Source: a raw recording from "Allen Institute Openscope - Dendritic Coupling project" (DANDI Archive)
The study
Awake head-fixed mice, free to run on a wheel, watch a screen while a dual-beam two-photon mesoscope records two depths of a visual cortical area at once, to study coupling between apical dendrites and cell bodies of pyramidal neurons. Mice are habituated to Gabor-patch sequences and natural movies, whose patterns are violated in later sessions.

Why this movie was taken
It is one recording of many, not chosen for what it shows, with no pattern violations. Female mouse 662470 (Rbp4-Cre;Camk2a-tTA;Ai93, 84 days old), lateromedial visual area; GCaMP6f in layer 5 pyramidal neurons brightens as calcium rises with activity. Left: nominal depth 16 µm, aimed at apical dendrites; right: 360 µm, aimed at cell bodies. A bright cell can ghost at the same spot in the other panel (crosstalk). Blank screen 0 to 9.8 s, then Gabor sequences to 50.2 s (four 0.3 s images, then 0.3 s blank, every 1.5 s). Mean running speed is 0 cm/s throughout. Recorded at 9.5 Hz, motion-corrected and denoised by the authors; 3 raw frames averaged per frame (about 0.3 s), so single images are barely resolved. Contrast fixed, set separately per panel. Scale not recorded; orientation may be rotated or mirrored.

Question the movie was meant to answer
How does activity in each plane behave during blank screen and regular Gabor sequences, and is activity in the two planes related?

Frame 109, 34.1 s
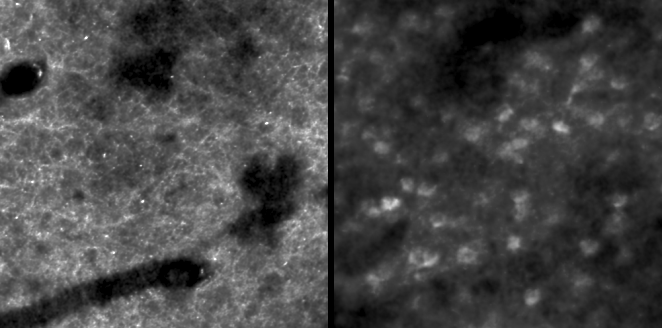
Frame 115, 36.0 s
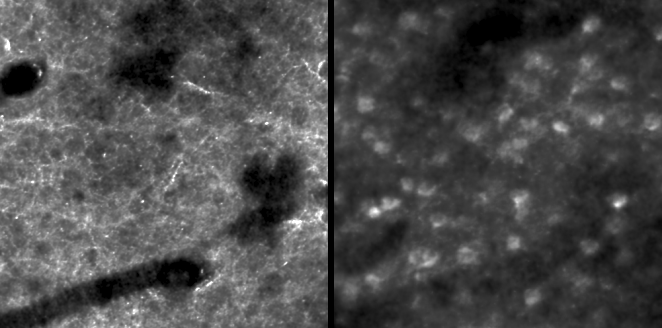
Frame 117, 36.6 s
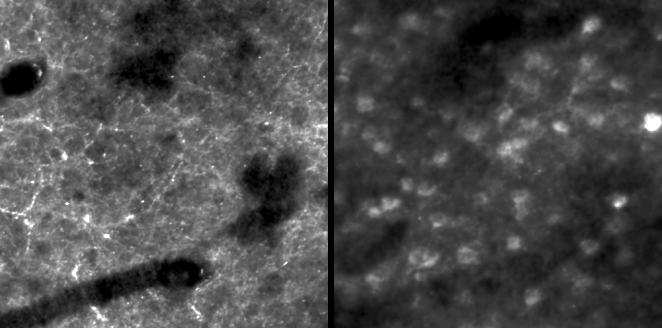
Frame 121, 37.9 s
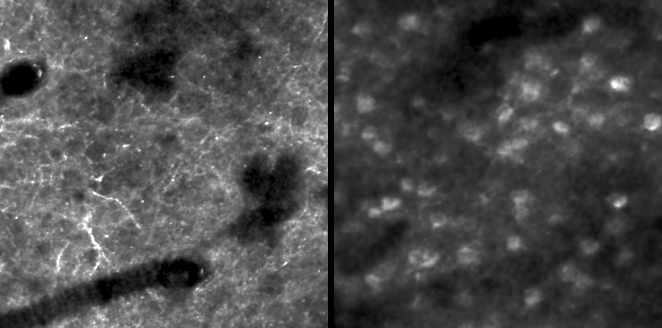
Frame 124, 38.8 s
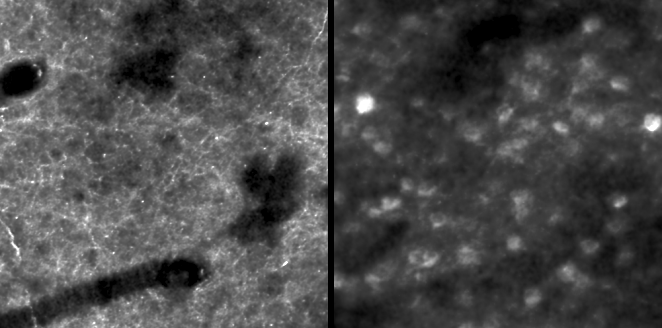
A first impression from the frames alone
Gabor-locked population signal appears only after the shift. The earlier measurements give a weak (about 2%) modulation at the Gabor period in both planes after 34 s, peaking about 0.7 s after sequence start, and none evident from 9.8 to 33 s under the same stimulus. Inference: internal state may gate whether regular images visibly recruit layer 5 in this area. Only about 11 cycles support it.

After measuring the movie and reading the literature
Picture-locked activity appears abruptly in a motionless mouse
In one recording, a mouse that never ran showed no measurable brain rhythm matching a repeating picture sequence for 16 repeats, then showed it in at least 10 of the next 11, in both imaging panels, once overall brain activity had jumped up; why it changed could not be tested.

The test that would settle the cause, the eye camera at 33-34 s, could not be run; what follows establishes a rhythm and its onset, not its origin.

A mouse that did not run saw a blank screen and then four-image Gabor sequences every 1.5 s while layer 5 of the lateromedial area was imaged. After 33.8 s the panel means swing at 1.50 s by 0.51% (dendrite plane) and 0.29% (soma plane), half peak-to-peak, in phase on 10 and 11 of 11 cycles. In the 16 sequences before, the swing is 0.05% and 0.04%, no more than chance. A free change-point lands at 33.8 s and detrending choices do not matter. Planting half the late rhythm early is detected; 30% is not. At least a two-fold difference is shown; absence is not.

In the dendrite plane the rhythm scales with tissue brightness, so it is not added light. In the soma plane it is nearly flat, so much of it may be fluorescence from other depths; an earlier vessel test of mine was spoiled by clipped pixels. A screen leak should also have appeared early and did not. After local background subtraction 9 of 46 cell-body regions lock late, 1 of 46 early. Images do not shift with the stimulus.

Gabor onset at 9.8 s evoked nothing here but 7-12% in mouse 660986, and activity begins to rise around or slightly before the next sequence onset. The simplest reading is a rise in arousal that restored responsiveness. Eyes closed or averted would look the same.

Other movies limit the claim. One of four other Gabor clips, the same mouse's V1, shows a similar switch, in stillness following a run. Mouse 660986 locks throughout and more at high activity. Mouse 647715 moves throughout and never locks; the violation movie locks weakly at another phase. In the main clip activity predicts locking across the step but not within either period. Both 662470 switches fall about 24 s into the block, which keeps an unrecorded stimulus change possible, though the V1 time is loose.

State-dependent evoked responses in stationary mice, with state-dependent coding reported in LM, are published (PMC12021030); locomotion raises layer 5 tuft and soma signals in V1 (PMC6974354); voltage imaging found weaker phasic responses with arousal (PMC5883328). What remains is one step-like example in layer 5 calcium: a known kind, worth checking against pupil over the whole block.

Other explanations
1. Eyes closed, half-closed or averted before 33.8 s (about 22%). It explains the missing onset response equally well. Nothing in the files for or against; it would make the gate optical, not cortical.
2. Unrecorded stimulus or monitor change 16 sequences into the block (about 8%). For: shared change-point in both 662470 clips. Against: the other two mice show no switch-on then, the record lists the same sequences throughout, and the V1 range is cycles 7-19.
3. Response always present, only scaled up with arousal (about 10%). Early residual of <=30% of late cannot be excluded.
4. Screen-light leak. My first vessel test was flawed: the darkest 3% of pixels are clipped at zero by the display. Repeated on unclipped pixels, the dendrite plane still rejects a uniform additive light (0.69 to 9.1 raw units with brightness). The soma plane is nearly flat and by itself does not reject it. A leak should however also be present early, under the same stimulus, and is not. Unlikely.
5. Crosstalk or out-of-focus light in the soma plane. Locked maps are uncorrelated (r=0.03) and dendrite-plane vessels leave no shadow, but the flat pedestal means diffuse soma-plane locking may come from other depths. Only 9/46 locally subtracted regions speak for cell bodies.
6. Lateral motion: rejected; axial motion untestable.
7. Chance: rejected by cycle shuffling and the free change-point.

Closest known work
PMC12021030 (opened), nearest: stationary mice, continuous images or gratings, spontaneous changes over seconds, larger evoked responses (N=28 mice) and better decoding in the high-arousal state; Fig. 3 reports cascade-dependent coding in all visual areas, LM included. Differs: spikes not layer 5 calcium; cycles of about 8 s rather than a step lasting at least 16 s. What is left: only a step-like example in layer 5 calcium with dendrite-layer signal.

PMC5883328 (opened): arousal reduced phasic responses to stimulus trains and hyperpolarised LM; opposite sign, but voltage, locomotion, and visual phasic tests in V1.

PMC6974354 (opened): V1 layer 5 soma and tuft calcium rise with gratings and locomotion; notes that untracked arousal may matter.

PMC10860604, PMC10192216 (opened): same type of sequences and mouse line, averaged over state.

PMC5105162 (abstract only): pupil-linked neuromodulation in quiet waking.

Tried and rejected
- My first vessel-based light-leak test: invalid for the darkest 3% of pixels (clipped); redone on unclipped pixels.
- Wrong period (scan 0.7-4 s), lateral motion, few bright cells, detrending choice: rejected.
- 'Half of the cells lock' (24/46): cut to 9/46 after background subtraction.
- Graded arousal effect within each period: no level-locking relation.
- General rule 'activity or running gives locking': fails in 647715 and the violation movie.
- Averaging/excerpting: 3-frame averages (0.32 s) resolve 1.5 s and apply equally early and late; fixed contrast clips 2% of interior pixels at zero and <0.03% at white. The authors' denoising and motion correction precede this and were not tested, but cannot easily make a stimulus-timed rhythm. The clip is a 50 s excerpt, so whether the rest of the block locks is unknown.
- Not run: pupil/eyelid split, full 9.5 Hz, whole block (data absent); two searches on eyelid closure and engaged states (limit reached).

